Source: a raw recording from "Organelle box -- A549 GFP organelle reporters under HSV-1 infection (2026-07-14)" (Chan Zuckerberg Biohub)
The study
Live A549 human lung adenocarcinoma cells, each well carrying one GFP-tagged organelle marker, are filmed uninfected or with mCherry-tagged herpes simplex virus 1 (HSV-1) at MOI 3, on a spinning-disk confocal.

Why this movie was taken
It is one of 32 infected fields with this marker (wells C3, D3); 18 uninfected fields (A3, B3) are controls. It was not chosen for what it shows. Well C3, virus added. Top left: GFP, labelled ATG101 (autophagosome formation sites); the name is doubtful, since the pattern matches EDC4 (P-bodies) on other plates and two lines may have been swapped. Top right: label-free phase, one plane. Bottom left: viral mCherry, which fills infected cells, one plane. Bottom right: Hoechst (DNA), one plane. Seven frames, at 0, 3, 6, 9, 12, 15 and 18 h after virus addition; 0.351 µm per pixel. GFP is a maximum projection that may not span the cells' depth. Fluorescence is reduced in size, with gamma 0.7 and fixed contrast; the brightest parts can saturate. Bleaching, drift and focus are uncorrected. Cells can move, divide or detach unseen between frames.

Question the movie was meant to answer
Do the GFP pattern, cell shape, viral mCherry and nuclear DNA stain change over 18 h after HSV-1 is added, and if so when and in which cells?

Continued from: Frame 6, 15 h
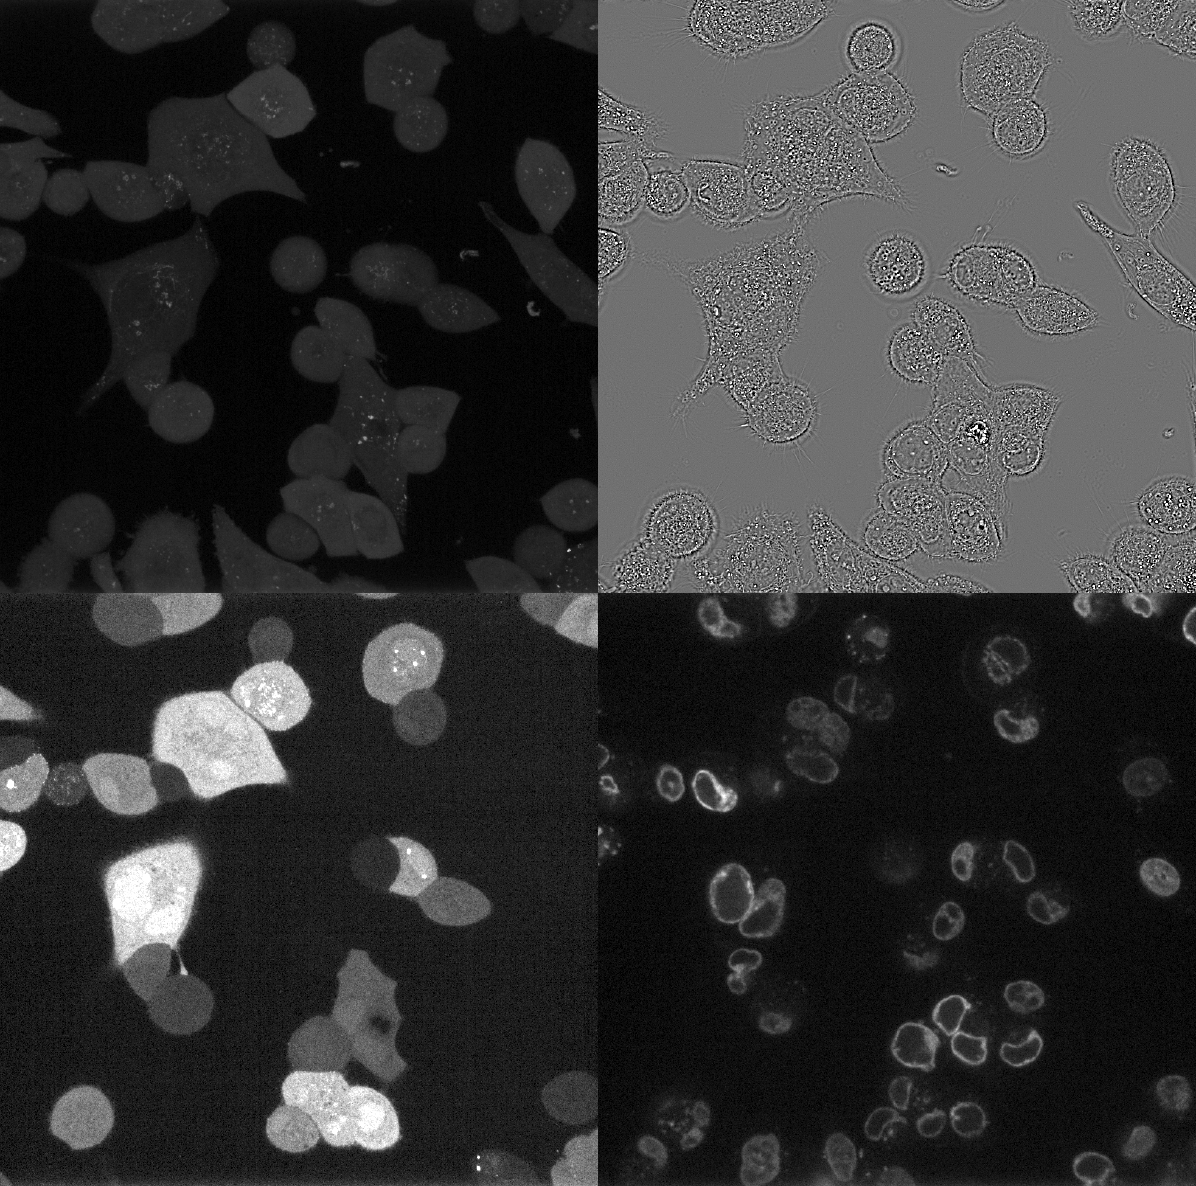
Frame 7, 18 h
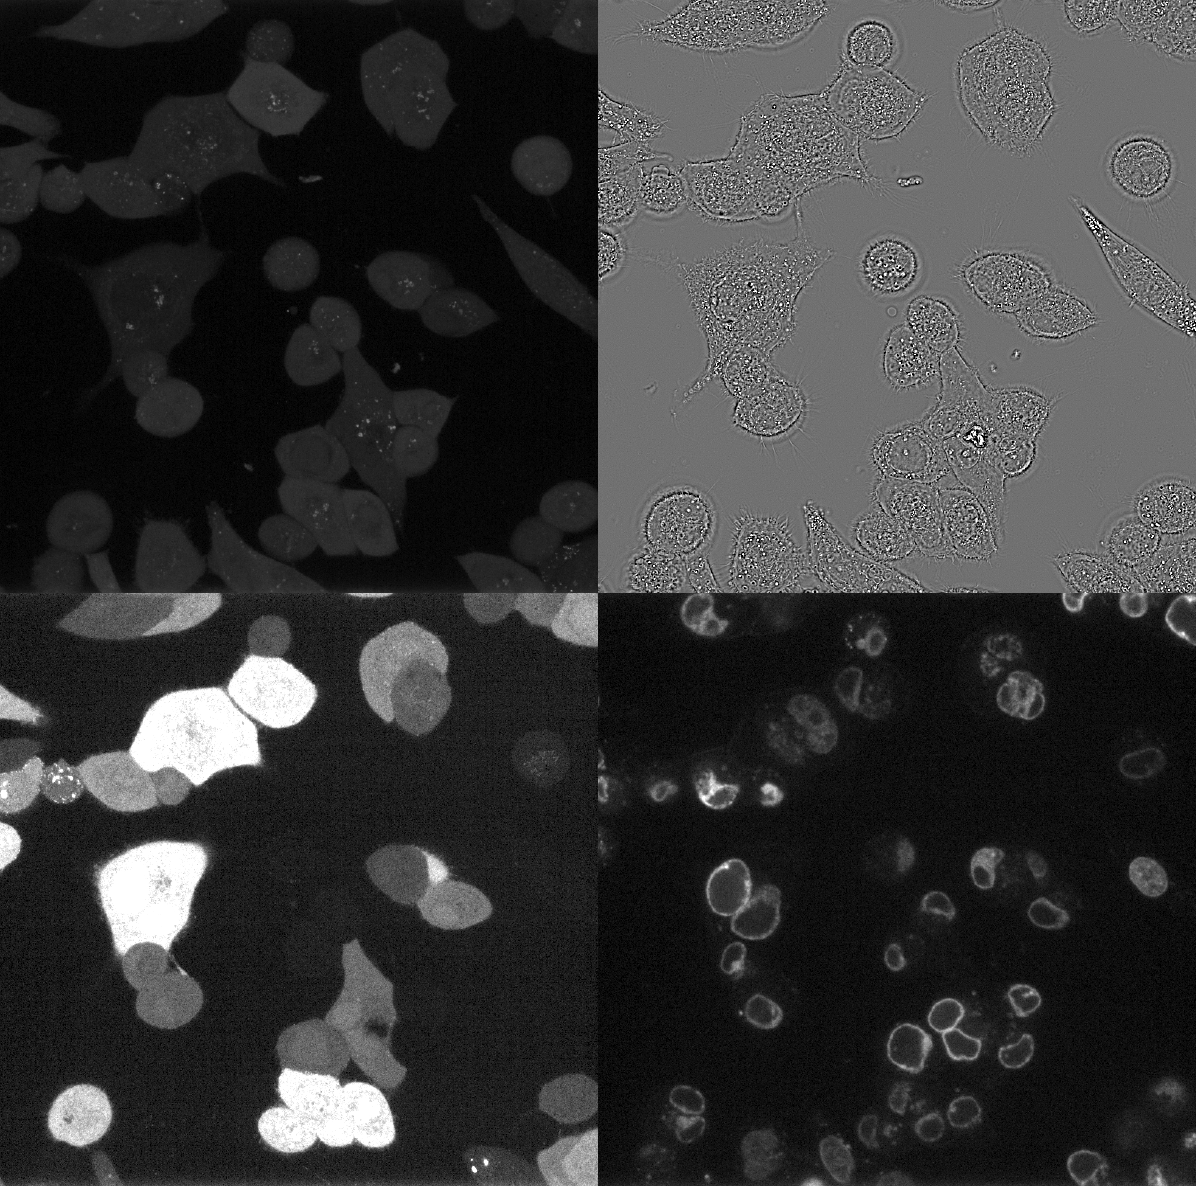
Infected cells now diverge: some keep accumulating viral protein, the earliest has levelled off, and a late cell only now shows infection. The triangular and large polygonal cells, the compact cell beside the latter and the lower central cluster have all brightened strongly. Saturation now hides whether their nuclear enrichment persists. The upper polygonal cell, first to express, has stayed near its 12 h level and lost its bright specks, so those structures dispersed or left the plane.

The oval cell beside the dark elongated one has rounded up, and its textured DNA has become a thin rim as weak, grainy mCherry appears, fitting late replication-compartment growth. The elongated neighbour stays dark with textured chromatin, so it lags or has escaped infection. Four small central cells have rimmed DNA yet mCherry at or barely above background: their infection may have stalled, or they are stressed.

The upper polygonal cell and its neighbour share an outline but keep a sharp mCherry boundary, again arguing against fusion. In the right-central pair, the bright cell shows only as a wedge beside its dim partner, probably overlapped or shrinking.

Perinuclear GFP puncta persist in strongly infected cells, and there is no widespread lysis by 18 h. Uninfected cells instead spread, divide and keep evenly textured nuclei, so retraction, rounding and rimmed DNA go with the virus.

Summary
HSV-1 enters, delivers its DNA to the nucleus, and turns the host cell to making viral protein. At 0 and 3 h no cell shows mCherry. By 6 h cells are retracting and the island is opening, while uninfected cells keep spreading. Viral expression appears at 6 h in two clear cells and two near background, reaches about seventeen by 9 h, and includes most cells by 15–18 h. This stagger probably reflects uneven dose, entry and cell state. From 6–9 h, nuclei lose their even texture and Hoechst withdraws to a rim, common by 12 h and sometimes around swollen nuclei. Expanding replication compartments are the likely cause, as in other infected cells (PMC6832731), though none is labelled here. Rounding is partly reversible, as some cells re-spread while making viral protein. Coarse perinuclear GFP structures are present in several heavily infected cells at 15–18 h. Most infected cells remain intact at 18 h.

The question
All four change, but not all for the same reason. mCherry begins between 3 and 6 h and rises through 18 h. Rimmed nuclei spread from 9 h, mostly in positive cells, and uninfected nuclei stay textured; four central cells with rims remain dark or barely positive at 18 h, so the link is not absolute. Cells retract from 6 h, often before mCherry, and covered area halves from 0 to 18 h; it halves nearly as far in another infected field of this well but grows in four uninfected fields, so retraction goes with the virus. The puncta loss from 0 to 3 h also occurs without virus, so it is not an infection effect. Later coarse perinuclear clustering, and a diffuse GFP that falls to about half, were not seen in uninfected fields, where diffuse GFP holds or recovers after its early dip; bleaching alone is therefore unlikely and reduced host synthesis is plausible. A confirmed marker is needed.

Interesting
First, early onset did not predict final output. The upper polygonal cell led at 6–9 h but levelled off by 12 h and was overtaken by the large polygonal and triangular cells, barely positive at 9 h. Those two hold three and two nuclei, so pooled genomes may raise output, although the lower cluster also saturates without clear merging; moderately sure, given one plane. Count viral genomes by FISH and track volumetric mCherry.

Second, merging seems selective. The triangular and large polygonal cells each gain a neighbour's nucleus between 6 and 9 h, and two rounded cells near the top become one evenly bright, two-nucleus cell by 12 h, while other touching cells keep sharp mCherry boundaries. Viral fusion is likely but unproven. Film membrane dye every few minutes, with a gB-null virus or fusion inhibitor.

Third, the triangular cell's scattered puncta at 9 h become threads and clusters at 12 h and coarse perinuclear clumps by 15–18 h. Infection may rebuild these structures, or membranes may gather the protein; fairly sure of the pattern, unsure of the cause. Stain EDC4, ATG101, LC3 and a Golgi marker, and compare vhs- and ICP34.5-mutant viruses.

